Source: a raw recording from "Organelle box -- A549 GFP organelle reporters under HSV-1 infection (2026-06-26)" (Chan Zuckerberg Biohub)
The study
Live A549 human lung adenocarcinoma cells, each well carrying one GFP-tagged organelle marker, are left uninfected or infected with mCherry-tagged herpes simplex virus 1 (HSV-1) at MOI 3 and imaged by spinning-disk confocal every 3 h. The collection sets organelle markers beside phase, DNA and virus signals over time.

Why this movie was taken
It is one of 9 uninfected control fields (well A2) for the H2BC21 marker, to compare with 32 infected fields (wells B2, C2). It was not chosen for what it shows. Four panels of one field: top left, GFP-H2BC21 (chromatin), a maximum projection that may not span the cells' whole depth; top right, label-free phase, one plane; bottom left, the virus's mCherry channel, one plane (no virus was added to this well); bottom right, Hoechst (DNA), one plane. 7 frames at 0, 3, 6, 9, 12, 15 and 18 h after virus was added to the infected wells; 0.352 µm per pixel. Contrast is fixed, gamma 0.7; the brightest parts can saturate. No correction for bleaching, drift or focus. Cells can move, divide or detach unseen between frames; fields of one well may overlap.

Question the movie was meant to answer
What do the chromatin marker, DNA stain, cell shape and mCherry channel look like over 18 h without virus, as a baseline for infected wells?

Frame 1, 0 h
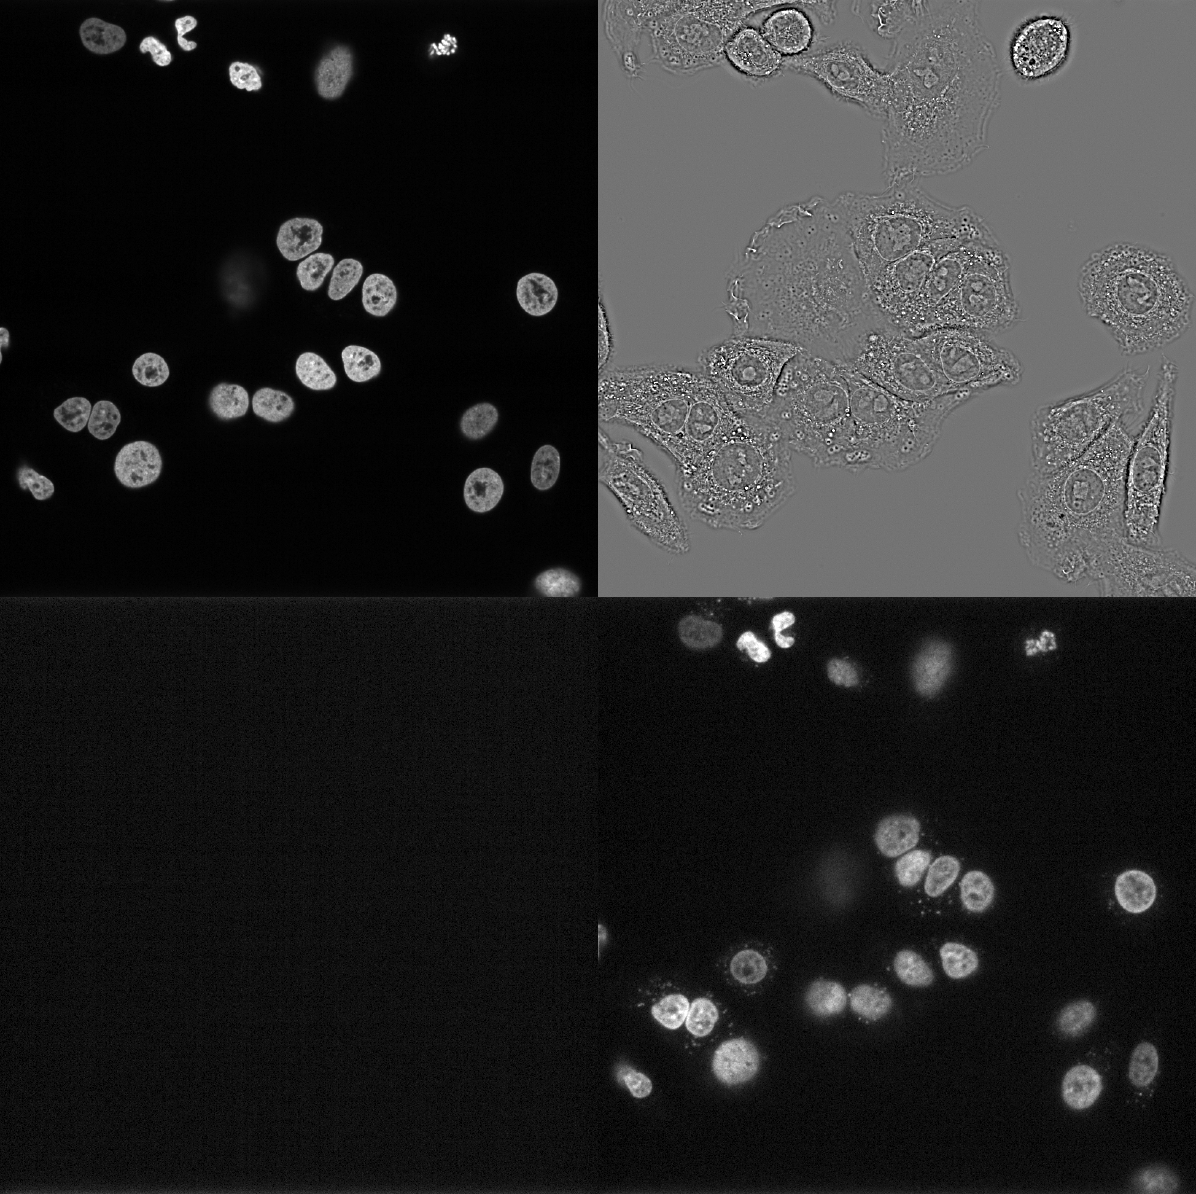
These are A549 lung epithelial cells, growing as small islands and scattered single cells with open space still to spread into. GFP-H2BC21 is a core histone that joins H2A, H3 and H4 in nucleosomes, so it reports how chromatin is packed, while Hoechst reports the DNA itself. In other work, HSV-1 replication compartments expand inside the nucleus and push host chromatin to its edge. This uninfected well shows what chromatin does without that pressure.

At 0 h most cells are in interphase: their oval nuclei carry finely textured H2B, with dark gaps that are largely nucleoli, matching the dense bodies in phase. Hoechst fills the same nuclei, and its faint specks around some of them are probably dye in lysosomes or mitochondrial DNA. The mCherry channel holds only background, as expected without virus.

The population is also cycling. Two rounded, touching cells near the upper edge hold compact, bright, curved chromatin, probably sister cells finishing division. Another isolated round cell carries clumped chromatin in a small cluster, which could be condensed mitotic chromosomes or apoptotic fragments; its fate should help decide. The blurred, dim nucleus of one broad, thin cell probably lies out of focus, so its low signal need not mean less histone.

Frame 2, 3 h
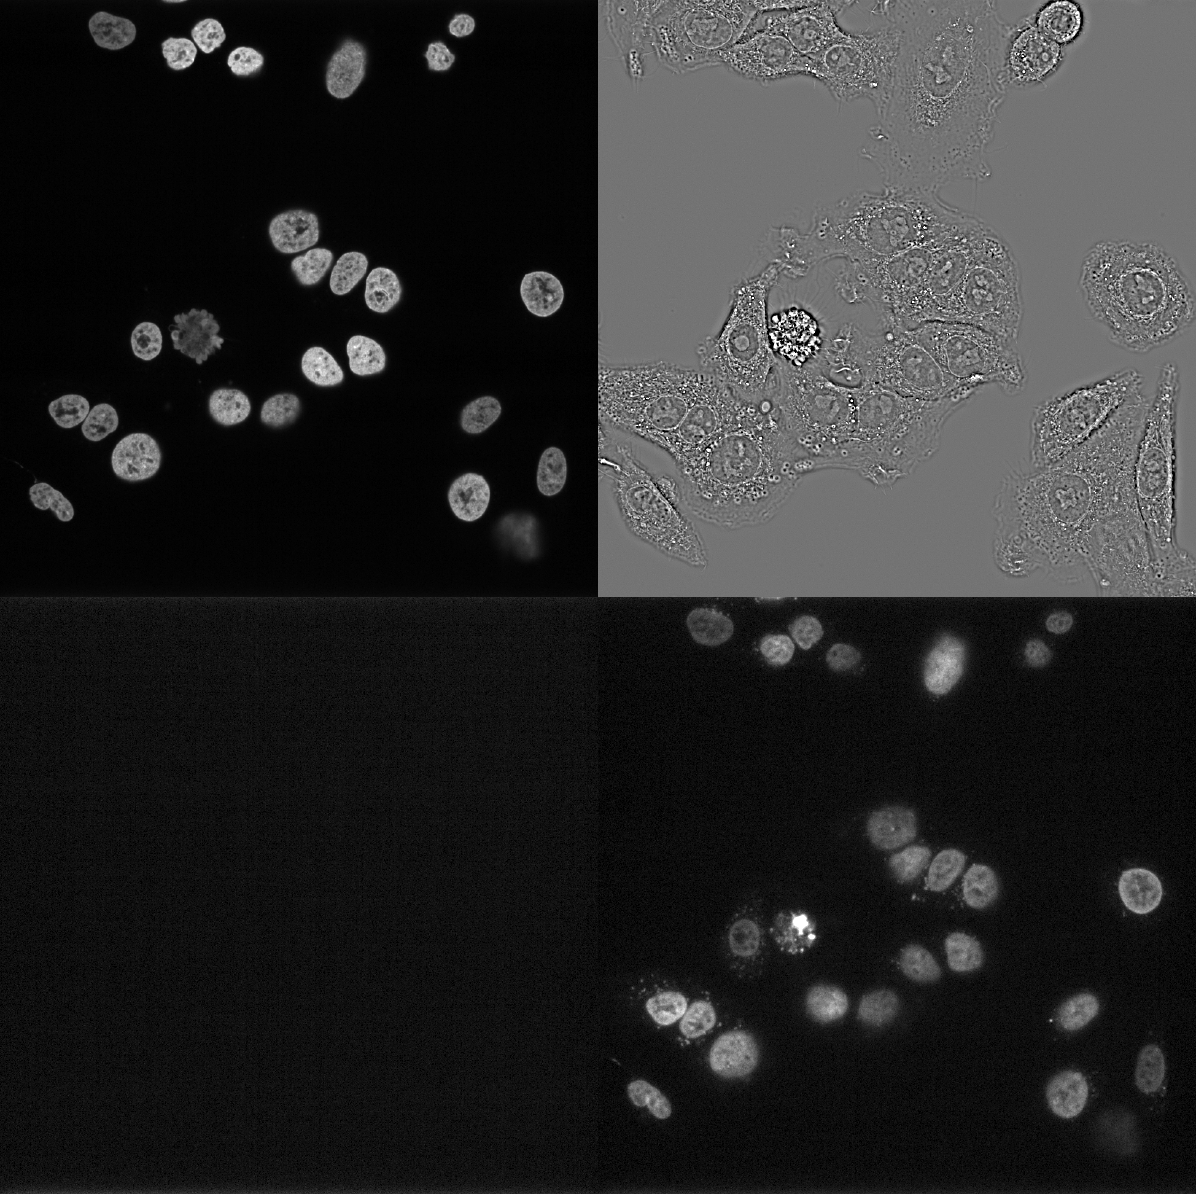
Within this interval two divisions finish and one cell dies, all without virus: mCherry remains at background. The upper pair, now flattened beside their neighbours, have rounded nuclei with interphase texture, so these sisters have exited mitosis, unpacked their chromatin and re-spread. The isolated round cell has given way to two touching cells with small, compact nuclei, which supports mitosis over apoptosis for its clumped chromatin at 0 h.

The broad, thin cell is gone from its place in the central island, leaving bare space and membrane scraps. A shrunken, heavily blebbed body about 17 µm wide beside that gap is probably the same cell, although the collapse itself fell between frames. Intensely Hoechst-bright clumps show its DNA collapsed, as in apoptosis, whereas its H2B signal is dim and spread through the lobed body, perhaps because histone has come off the DNA. Its blurred nucleus at 0 h was not clearly an early sign of trouble: a flat, intact cell in the lower-right group now carries a similarly blurred, dim nucleus, so defocus in a thin cell is a sufficient explanation.

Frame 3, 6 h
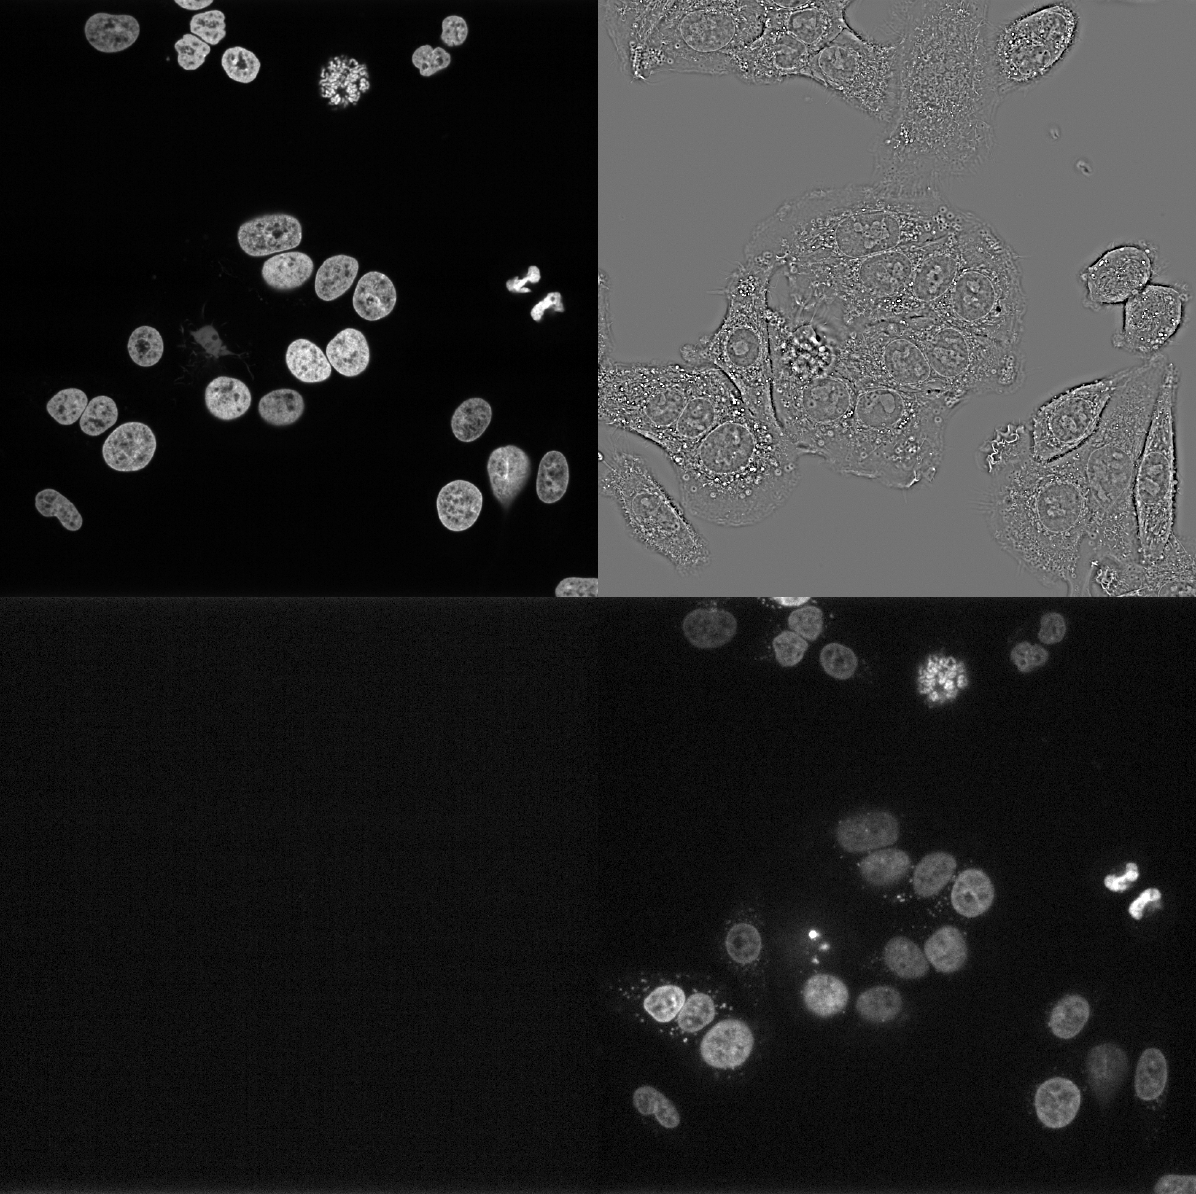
Uninfected cells keep entering and leaving mitosis, still with only background in mCherry. The isolated cell on the right, flat with one interphase nucleus at 3 h, is now two touching cells, each with a compact, curved H2B- and Hoechst-bright mass, as in telophase. It therefore entered mitosis and separated its chromosomes within 3 h. The broad upper cell has condensed its chromatin into separate clumps and lost its visible nucleus and nucleoli in phase, fitting prometaphase, though it has not yet rounded up.

The young sisters near the upper right now share what looks like one elongated outline containing two lobed nuclei. They may be tightly apposed, or cytokinesis may have failed and left one binucleate cell. In the lower-right group, the nucleus blurred at 3 h is probably the one now sharper and teardrop-shaped, inside a flat cell that looks healthy in phase.

The dead cell is still a lumpy, granular body roughly as wide as before, but its blebs have lost their sharp, refractile edges, as when a dying cell's membrane fails. Its H2B has drawn into a small angular core with thin radiating strands, and only a few Hoechst-bright specks remain in plane, probably as its chromatin breaks down. Neighbours have spread over much of the gap.

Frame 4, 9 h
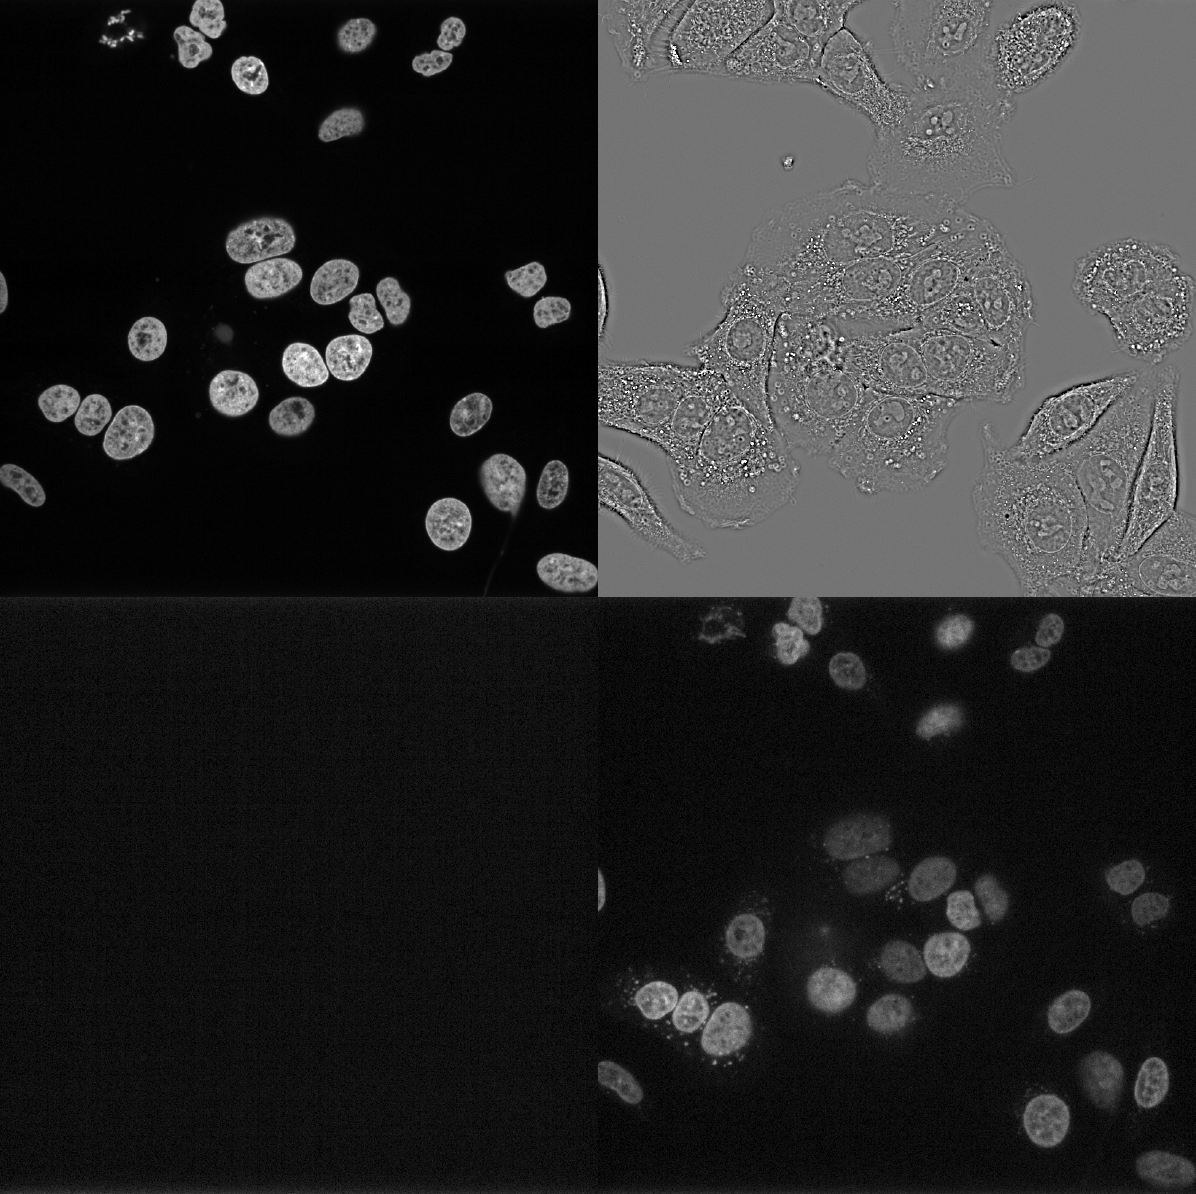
Three mitoses have now produced separate nuclei, including one that began and finished unseen. The prometaphase cell has yielded two flat daughters with interphase nuclei, and the isolated telophase pair has also decondensed its chromatin and re-spread. At the right of the central island, two smaller nuclei replace one large nucleus, so that cell passed through mitosis within 3 h. At the upper left, another nucleus has given way to a loose ring of condensed chromatin in a still-flat cell, fitting prometaphase.

The young upper-right sisters still share one outline around two nuclei. The isolated pair, clearly two cells at 6 h, now also shows no obvious boundary between its nuclei, so a shared outline alone cannot tell apposed sisters from failed cytokinesis.

In the lower-right group, the teardrop nucleus now trails a thin H2B thread at least 30 µm long. This could be a chromatin bridge left by faulty segregation, with tension drawing out the nucleus, or a nucleus deformed as its cell moves; its far end is out of view.

The dead cell's bright Hoechst specks have gone and only a faint H2B blob remains; neighbours may be engulfing its granular debris. mCherry stays at background, so this turnover is normal baseline.

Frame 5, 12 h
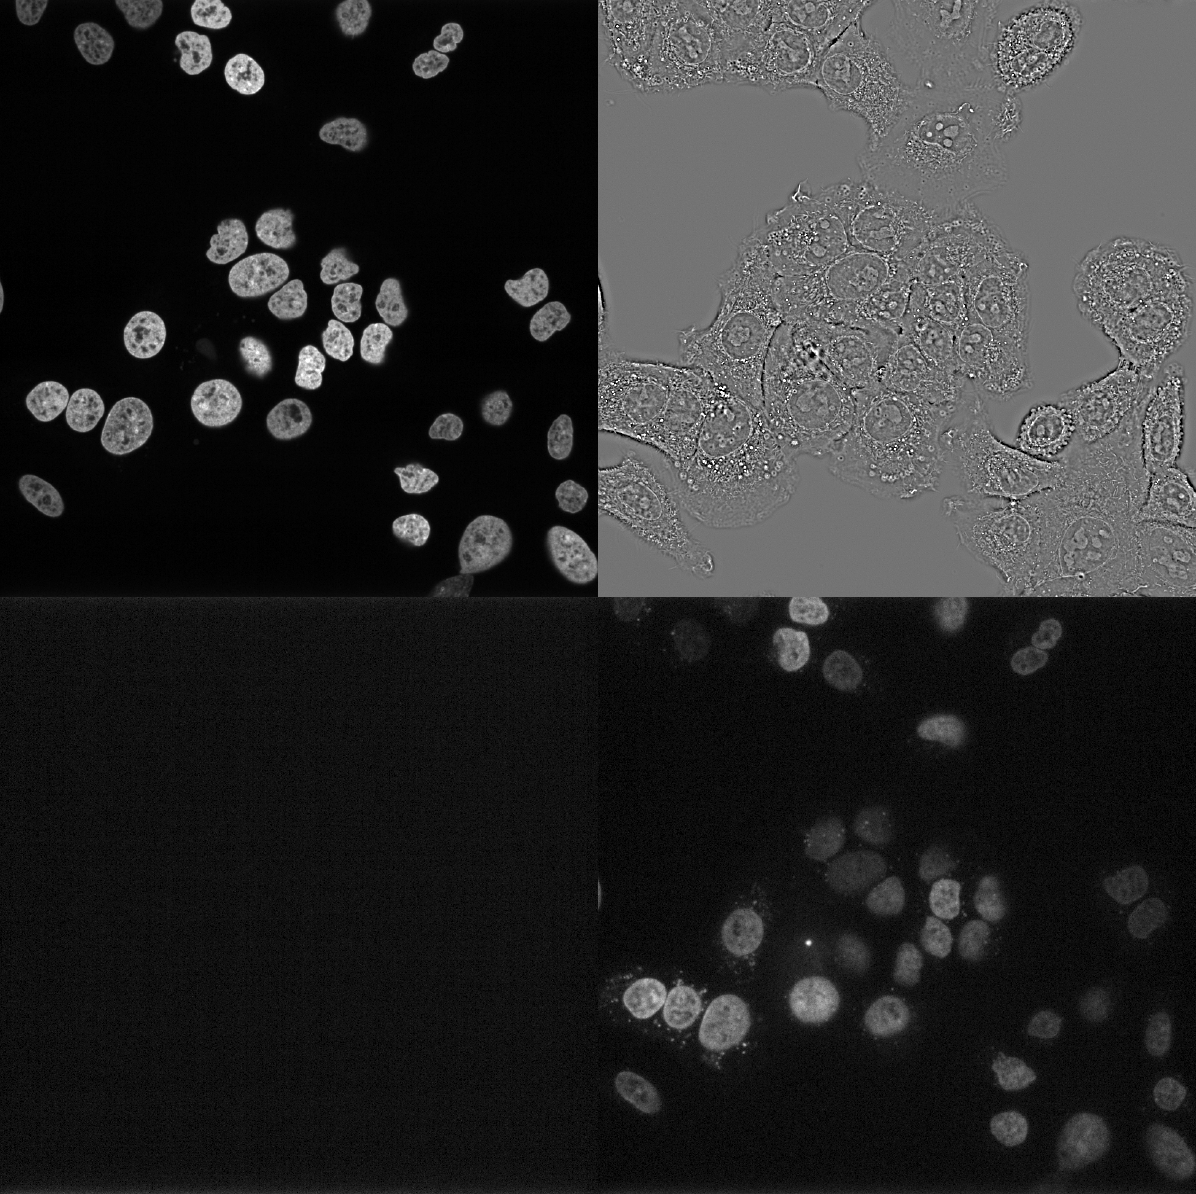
A wave of divisions has swept through this uninfected field: by position, about seven interphase nuclei have been replaced by pairs of smaller ones, four in the central island and probably three in the lower-right group. Each cell therefore condensed, segregated and decondensed its chromatin within 3 h. Many daughter nuclei are still indented or lobed, as expected soon after nuclear envelopes reform around separated chromosomes. The clustering in time could be chance or partial synchrony, perhaps from plating. The upper-left prometaphase ring has given way to interphase nuclei near the edge, although pairing the sisters is uncertain.

The teardrop nucleus now tapers toward a second nucleus entering view, as a chromatin bridge might. That nucleus, though, has only about a third of its mean H2B signal, whereas new sister pairs in this field match within about 10%, so a chance meeting of unrelated nuclei is at least as likely.

The isolated right-hand sisters now show a dark cleft between their nuclei; the upper-right pair still shows none, which favours failed cytokinesis there. One tight Hoechst speck near the dead cell's fading H2B remnant suggests that some compacted DNA persists, so the earlier specks may have merely left the focal plane. mCherry remains at background.

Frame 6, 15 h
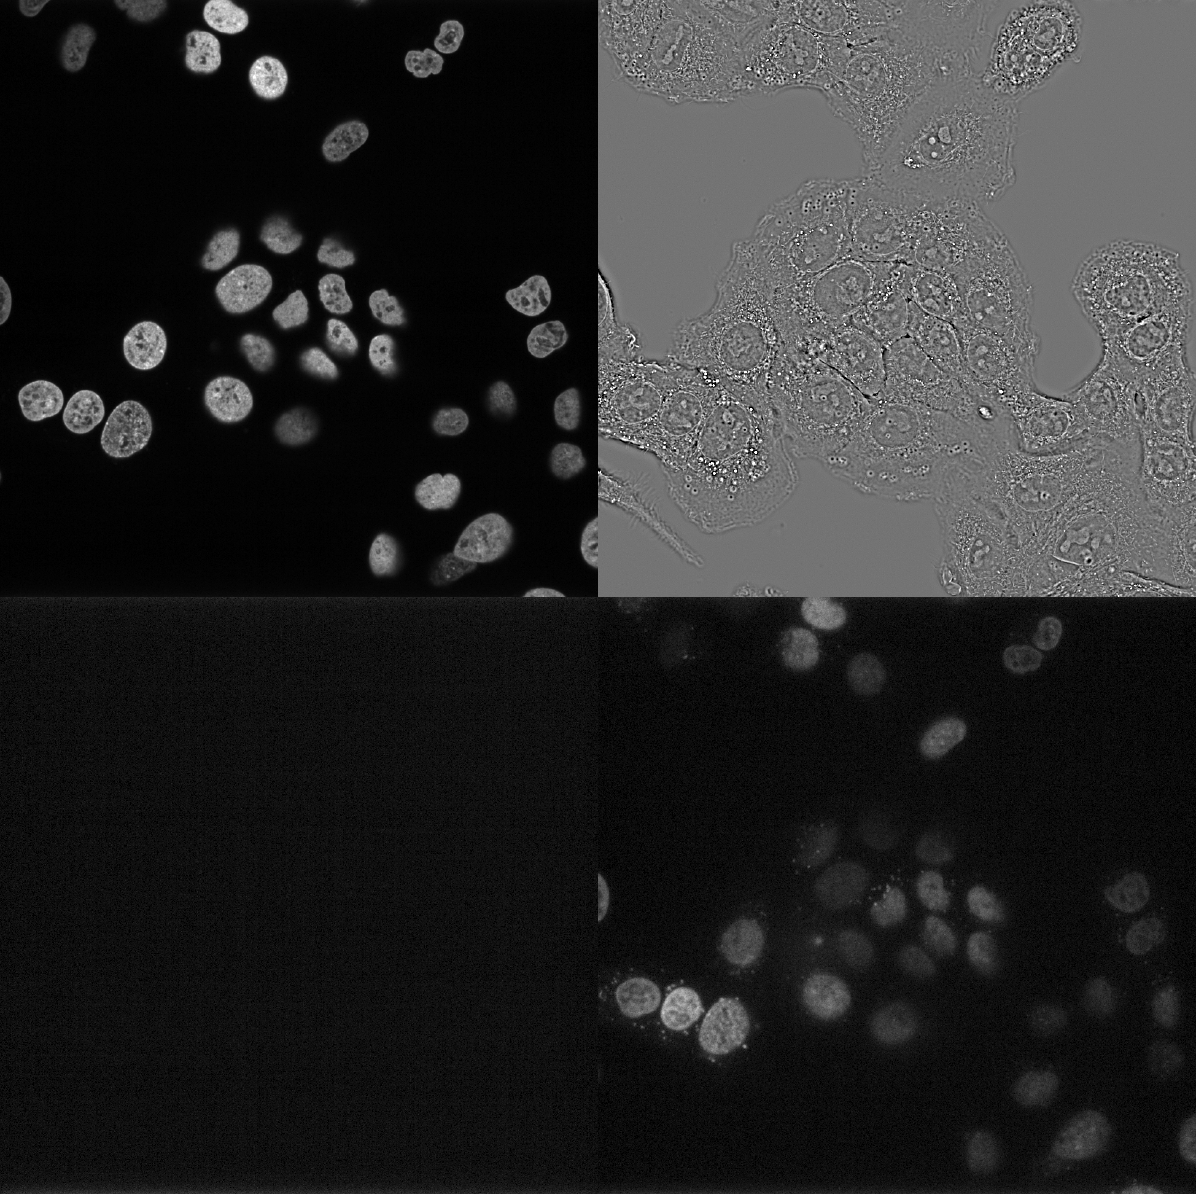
The division wave has paused: no nucleus shows mitotic chromatin at 15 h, and the central island keeps the same nuclei as at 12 h, so its daughters are now remodelling in early interphase. Several lobed nuclei have become smoother, probably as chromatin decondenses and the cells flatten, although others stay notched. Softer H2B texture in some nuclei probably reflects focus. The weaker Hoechst does not: it has fallen since 0 h, about tenfold in one large island nucleus that never divided and kept its H2B brightness while doubling in area, yet only by about a third in a lower-left cell. Uneven loss suggests that cells shed the dye at different rates, on top of any bleaching and dilution; A549 cultures include cells that exclude Hoechst (PMC2234429). None of this means lost DNA.

The small, compact cell in the lower-right group has spread, and its neighbours now link the islands more continuously. The lower-left cell has migrated almost out of view, leaving a thin trailing process.

The teardrop nucleus now directly abuts the dimmer one. Linked sisters drawn together would fit, but their unequal H2B favours overlap of unrelated nuclei. The upper-right pair still shows no boundary, and one of its nuclei is deeply lobed. The dead cell's H2B remnant has almost vanished, while a Hoechst speck persists. mCherry remains at background.

